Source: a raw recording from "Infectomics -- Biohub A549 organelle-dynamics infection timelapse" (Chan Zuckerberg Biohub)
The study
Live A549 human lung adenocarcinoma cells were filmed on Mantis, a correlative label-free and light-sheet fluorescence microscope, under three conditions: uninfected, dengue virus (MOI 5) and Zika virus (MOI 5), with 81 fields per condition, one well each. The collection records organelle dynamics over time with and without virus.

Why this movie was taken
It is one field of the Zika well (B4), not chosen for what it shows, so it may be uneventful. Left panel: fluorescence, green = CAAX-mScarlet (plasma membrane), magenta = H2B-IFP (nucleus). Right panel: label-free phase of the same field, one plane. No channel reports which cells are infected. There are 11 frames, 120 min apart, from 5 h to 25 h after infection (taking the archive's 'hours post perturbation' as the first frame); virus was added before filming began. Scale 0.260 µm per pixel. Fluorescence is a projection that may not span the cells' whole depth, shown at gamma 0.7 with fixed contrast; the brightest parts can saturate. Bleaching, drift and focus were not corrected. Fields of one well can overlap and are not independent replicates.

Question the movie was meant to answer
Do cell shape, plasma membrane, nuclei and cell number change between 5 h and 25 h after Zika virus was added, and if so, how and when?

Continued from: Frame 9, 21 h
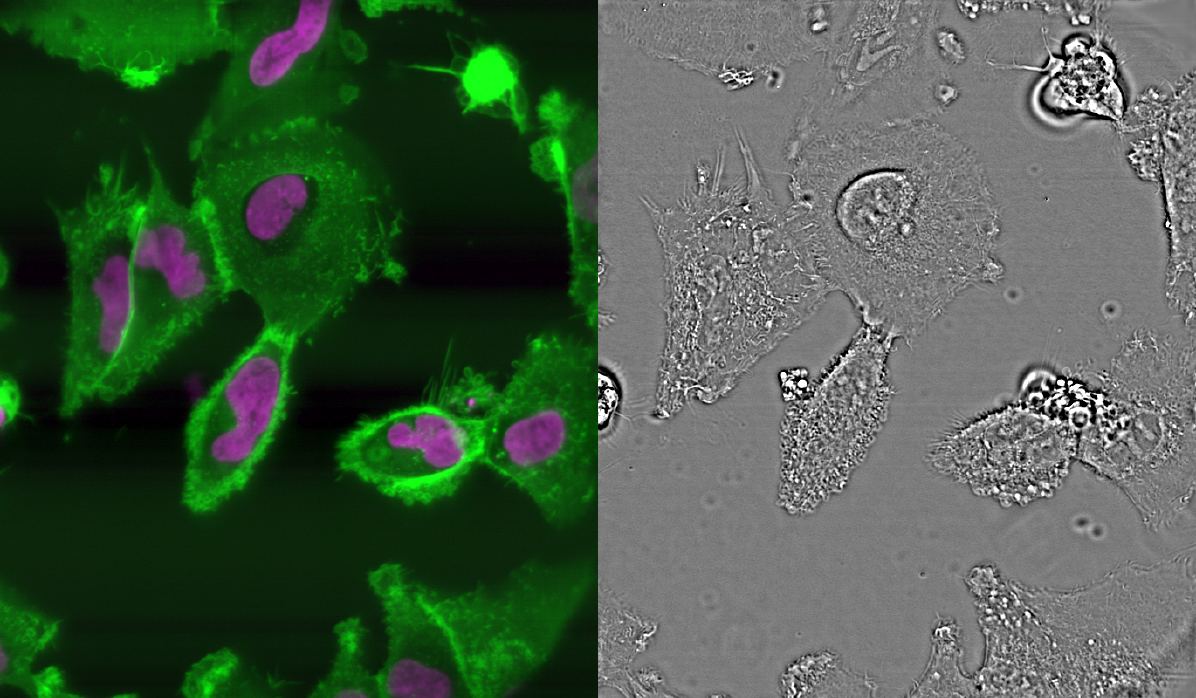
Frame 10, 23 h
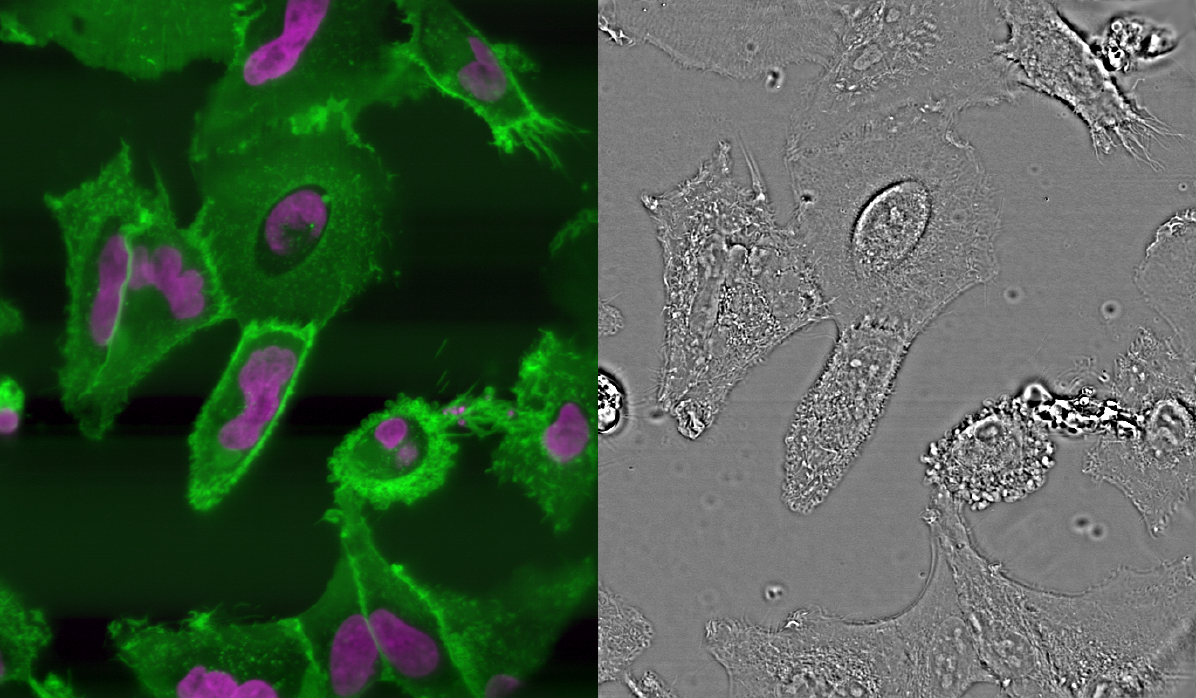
The lobed-nucleus cell is now under clear stress or strong contraction: it has rounded up and is ringed with blebs. Its H2B shows only one small dense body and a fainter one, inside an oval that phase still outlines. Early apoptosis is possible, but rounding lifts the nucleus, and separate lobes of one nucleus would appear as such bodies if the rest lay outside the imaged depth; retracted cells in uninfected wells show similar cut-off H2B and have whole nuclei 2 h later. Blebbing alone can also be reversible. H2B bodies lie in the refractile debris strung from it to its neighbour, which keeps an intact nucleus.

The flat partner's H2B has again withdrawn from part of its sharply outlined oval, with CAAX puncta in the gap. Its total H2B has dropped by about a third since 21 h while the cell stays well spread, so tilt or bulging of the nucleus remains likelier than an inclusion pushing chromatin aside.

Where the compact cell sat, an attached cell with a nucleus and retraction fibres now lies beside a refractile body. The compact cell may have respread, or it may be that body, with the attached cell an immigrant. Cells along the lower edge have advanced, two sharing a membrane contact, probably by migration. The putative daughters remain joined.

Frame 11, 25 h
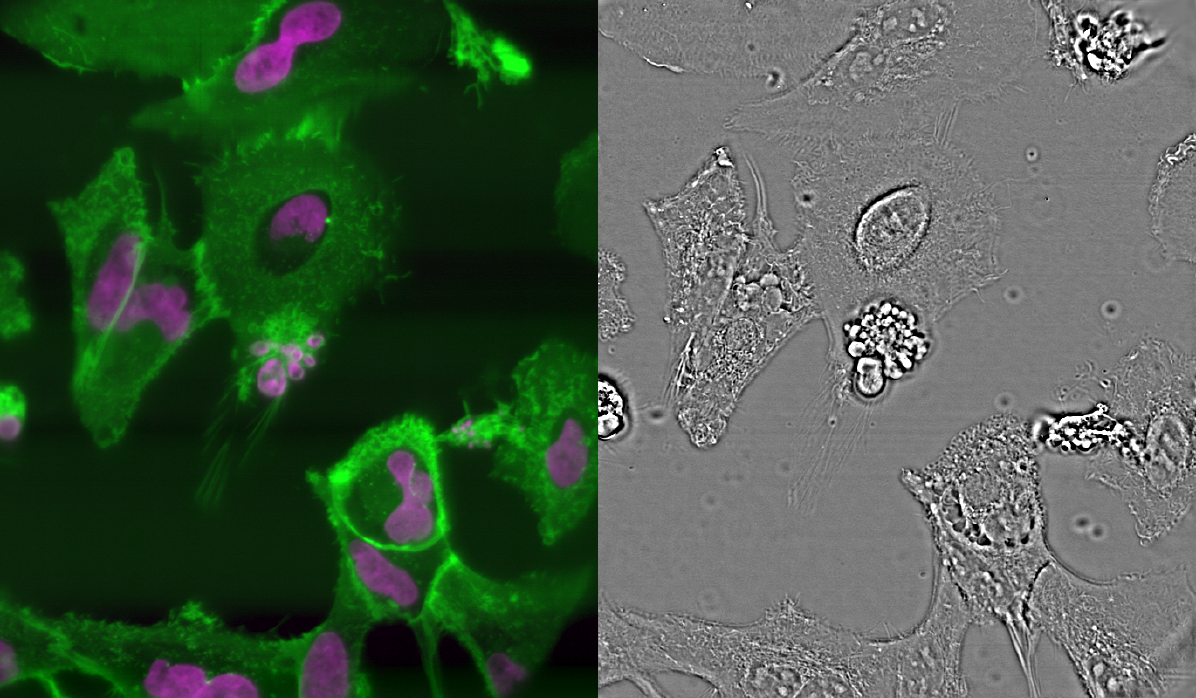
The elongated cell below the flat partner has almost certainly died, in the clearest apoptosis of the movie. At 23 h it was intact with a lobed nucleus; now its upper end holds a cluster of refractile, membrane-bound bodies, several containing H2B, and retraction fibres mark its former footprint. Caspase-driven nuclear fragmentation and blebbing can finish within 2 h.

Its blebbing neighbour has survived the interval, unless another cell took its place. The blebs have given way to ruffled membrane, and a broad, multilobed nucleus fills the space where only small H2B bodies showed. Phase now reveals dark, crescent-shaped spaces around its nuclear region. They resemble vacuoles, and similar crescents ring nuclei in two other fields of the Zika well at 25 h, but not in three uninfected fields examined. Zika causes cytoplasmic vacuoles in neural progenitors [PMC9555206], so this is the most virus-like change here, yet still unproven. A neighbour now presses against the cell's curved border. Vacuole-like bodies have also appeared in one putative daughter.

The flat partner's H2B is again incomplete inside its persistent phase oval, hardly changed in total since 23 h, as expected of a nucleus still partly outside the imaged depth. The upper-edge cell has gone, leaving membrane fragments and the refractile body; it may have migrated or died.

Damage is late and patchy, compatible with Zika but not attributable to it here.

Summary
A549 cells balance actin-driven protrusion against adhesion and contraction, so migrating cells ruffle at the front and leave tails and retraction fibres. Zika replicates on remodelled ER, which in A549 cells can cluster on one side of the nucleus [PMC13288479]. From 5 to 11 h, most cells spread and moved, and a compact pair flattened and separated. From 13 to 15 h, an elongated cell with a cleft nucleus crossed the gap, its nucleus travelling about 55 µm in 2 h. One flat cell's H2B was partial at 5 and 7 h and complete at 9 h; its partner's was partial at 17, 23 and 25 h and nearly complete between, while both cells stayed spread. The first of these had probably divided by 19 h, since two cells, each with roughly half its earlier H2B, occupied its place. Probable deaths appeared at the field edge from 17 h and beside a lobed-nucleus cell at 19 h, and an upper-edge cell was lost by 19 h. By 25 h, an elongated cell beside the flat one had broken into H2B-containing bodies, almost certainly apoptosis, while others remained attached and lower-edge cells had advanced.

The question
The movie answers this partly for change and not at all for cause. Shape and membrane changed throughout, mainly through migration and respreading (5, 11 and 15 h); severe rounding, blebbing and fragmentation were late and patchy (17 to 25 h). Nuclei were often lobed by 21 and 25 h, but irregular chromatin was already present at 5 h, and lobed and dumbbell nuclei also occur in uninfected fields. Net cell number is unresolved: one probable division and a few probable or near-certain deaths were mixed with cells crossing the field edges. The culture did not collapse by 25 h. Refractile dying cells also occur in uninfected fields, and in other A549 work Zika apoptosis by 24 h was absent or limited to about 10% of infected cells, depending on strain [PMC6912272]. Without an infection marker or replicate wells, none of this can be assigned to Zika.

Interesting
1. H2B repeatedly becomes incomplete inside a persistent oval in the flat pair (5, 7, 17, 23, 25 h). Its total signal falls by up to about 60% and recovers to nearly double within 2 h, and it falls when the phase rim is sharp. Chromatin squeezed aside would keep its total, so a nucleus tilting or bulging out of the imaged depth is the likelier cause; retracted uninfected cells show similar cut-off H2B. Confidence is moderate to high. Full-depth 3D imaging with a lamin label would settle it.

2. Lobed nuclei become conspicuous (15, 21, 25 h), including the putative daughters, the elongated cell before it died and a dumbbell nucleus near the upper edge. Viral cytoskeletal remodelling, faulty mitosis or ordinary A549 variation could explain this. Confidence in a real increase is low, because few nuclei are in view. Blind scoring across all infected and uninfected fields, with lineage tracking and viral-antigen staining, would test it.

3. At 25 h, the recovered cell with a multilobed nucleus has dark crescents around its nuclear region in phase, within a bright CAAX ring. Two other fields of the Zika well show such crescents, and three uninfected fields do not. Virus-induced vacuoles are plausible, since Zika vacuolates neural progenitors [PMC9555206], but fields of one well are not replicates; overlap with the curved neighbour, or engulfment by it, is less likely. Confidence is moderate in the pattern, low in the cause. ER, lysosome and viral-antigen labels across replicate wells would test it.

